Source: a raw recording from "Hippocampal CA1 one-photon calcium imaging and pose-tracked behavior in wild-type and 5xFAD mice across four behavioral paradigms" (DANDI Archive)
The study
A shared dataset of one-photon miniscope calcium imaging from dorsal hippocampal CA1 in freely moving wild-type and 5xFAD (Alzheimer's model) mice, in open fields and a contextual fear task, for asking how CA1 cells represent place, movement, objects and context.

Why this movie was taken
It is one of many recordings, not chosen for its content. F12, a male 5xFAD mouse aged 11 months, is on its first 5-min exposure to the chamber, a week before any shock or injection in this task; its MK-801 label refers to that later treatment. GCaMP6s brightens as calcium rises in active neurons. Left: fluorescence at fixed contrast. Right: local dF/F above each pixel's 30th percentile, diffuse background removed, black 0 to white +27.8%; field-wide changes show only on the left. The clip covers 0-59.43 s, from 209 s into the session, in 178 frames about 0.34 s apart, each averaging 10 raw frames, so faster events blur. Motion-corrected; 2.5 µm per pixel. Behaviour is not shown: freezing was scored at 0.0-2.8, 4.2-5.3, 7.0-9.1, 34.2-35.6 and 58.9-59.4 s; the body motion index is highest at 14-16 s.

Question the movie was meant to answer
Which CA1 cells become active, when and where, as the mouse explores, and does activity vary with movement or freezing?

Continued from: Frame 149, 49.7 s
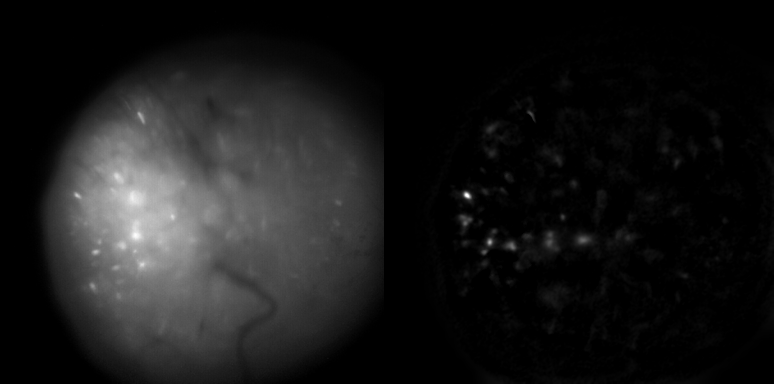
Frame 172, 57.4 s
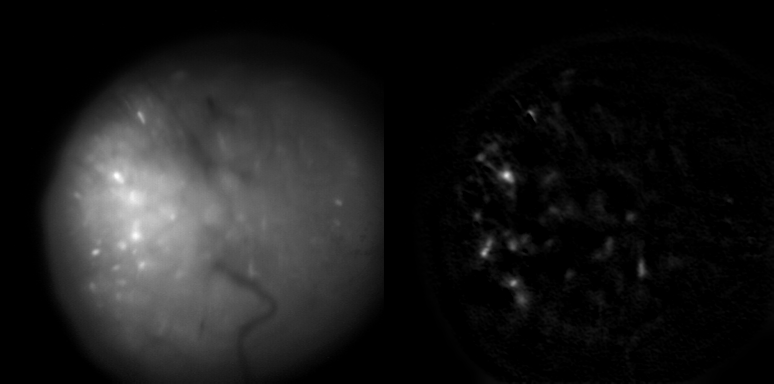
CA1 activity passes through several brief local bursts in an otherwise quiet cluster, with no freezing scored. The soft source beyond the inner edge fades by 51.0 s, while its companion patch persists and sharpens into a compact spot by about 54 s. A cell inside the cluster lights up at 50.4 s, and a neighbour on its inner side joins at 52.0 s; both are bright at 52.4 s and dim by 53.7 s as separate cells brighten toward each end of the cluster. They lie tens of micrometres from the mid-cluster cell of earlier notes, which stays near its baseline.

At 55.4 s the recurrent burster between the endmost and mid-cluster cells flares with an adjacent cell, strong in raw fluorescence too; it still dominates at 56.1 s and is weak again by 57.4 s. Its position and shape match earlier bursts, so input is returning or the cell is intrinsically burst-prone. By 57.4 s a cell toward the end away from the vessel surges, its raw signal rising too, so firing is likely, although streaks there suggest some tissue or focus shift.

The long-active outer-edge cell weakens to a low level by 53.7 s, so its probable sustained firing ends without freezing. The elongated source near the vessel is clear by 54.7 s and persists, outlasting the short bursts.

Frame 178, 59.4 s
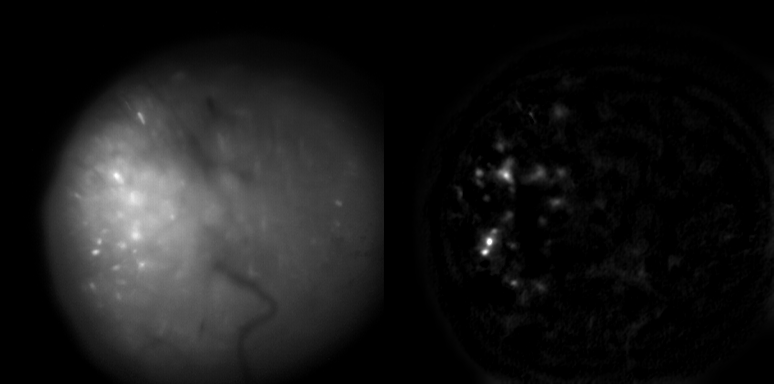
Neighbouring CA1 cells between the outer edge and the endmost site fire in sequence, and this continues into the freezing bout scored from 58.9 s. Three adjacent spots separate by 57.8 s as smearing clears, so a tissue or focus shift probably contributes to their first appearance. Their later courses differ, though: the upper cell, which also burst at 41, 43 and 48 s, is strong at 58.1-58.4 s and then dims, while the middle one, active in many earlier bursts, jumps by 58.8 s to become the brightest source and stays high, and the third remains bright throughout. This fits staggered bursts in separate cells, and the middle cell's rise precedes scored freezing.

Beyond the inner edge, a soft source flares at 58.4 s and fades as a diffuse patch emerges between it and the cluster, probably deeper cells. The cell that surged by 57.4 s weakens only late, and the elongated source near the vessel is almost lost by 59.1 s.

Raw fluorescence falls across the whole field by about 9% from 57.8 to 59.4 s, beginning before freezing is scored and continuing into it. Over the clip, small changing groups fire during both movement and freezing, whereas this field-wide level tends to sink with freezing and recover with movement.

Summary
CA1 pyramidal cells fire when entorhinal and CA3 excitation outweighs local inhibition. Their spikes admit calcium, which GCaMP6s reports with a lag and slow decay. Here, small, changing groups fired, mostly in one cluster where expression or focus may be better. At 0 s about a dozen cells were bright during freezing; by 10.1 s a largely different set was, including a site and a soft source that had already fired together at 4.0 s. Activity broadened during vigorous movement near 15 s and thinned by 24.8 s. A local surge followed at 25.5-26.2 s and passed to cells at both ends of the cluster by 27.9 s. The cluster was almost silent at 37.6 s, burst along its outer edge at 40, 43 and 47.7 s, was quiet again at 50-55 s, and fired in sequence from 58 s into freezing. Most signals lasted a few seconds, as expected from bursts followed by calcium clearance. The endmost cell instead held a plateau from about 3 to 35 s and then sank slowly to the end of the clip.

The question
Partly answered. The movie shows well which sites brightened, where and when: compare 0.0, 10.1, 27.9, 40.3, 43.0 and 59.4 s. Spike timing is blurred, and overlapping deeper cells make some identities uncertain.

Behaviour relates to the whole-field signal but not visibly to the extent of single-cell activity. Raw fluorescence sank during the later four freezing bouts and recovered as movement resumed after them (9-10 and 35-38 s); it averaged about 6% lower in freezing, more than expected from shifting the freezing record in time (p about 0.01), and it rose with the motion index. The same direction appears in this mouse's later session and in three other mice. Neuropil activity, arousal, blood volume or optics could cause it: haemodynamic occlusion contaminates such imaging (PMC12119086). The area of active spots was no smaller in freezing, cells switched on during it (2-2.7, 7.4 and 34.6 s), and silence came without it (37.6 s). With five short bouts and no position data, place coding cannot be tested.

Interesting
1. The endmost cell's raw signal stayed flat for about 30 s, then fell with a time constant near 17 s, about ten times slower than the isolated cell at 0 s. The halo across the field lasted about 20 s. Sustained firing, impaired calcium clearance, amyloid-related hyperactivity or a labelled astrocyte could explain this; the persistence is clear, its cause is not. In APP/PS1 mice, CA1 was hyperactive in exploration but suppressed in quiet wakefulness (PMC9723144). Test with deconvolution across sessions, wild-type littermates, cell-type staining, plaque staining and electrophysiology.

2. A site between the endmost and mid-cluster cells burst near 4, 10, 21, 38, 48 and 55 s, with closely matching position and shape. The strong burst at 16 s came from a source centred about 7 µm away, probably a neighbour. The site may be a place cell revisiting its field or an intrinsically burst-prone cell; its two lobes leave open whether one cell or two fire. Test by extracting footprints and aligning events with tracked position.

3. After the thinning at 24.8 s, neighbouring cells surged together within about 0.7 s, and outer-edge cells did so again near 40, 43 and 47.7 s, all without freezing. In novel exploration, voltage imaging shows CA1 ensembles firing together in both locomotion and immobility, tied to theta rather than ripples (PMC12517686), so shared theta-related input is as plausible as a ripple. Local co-activation is likely, but scattered light may inflate it. Test with full-rate, demixed traces, shuffle controls and simultaneous local field potential recording.

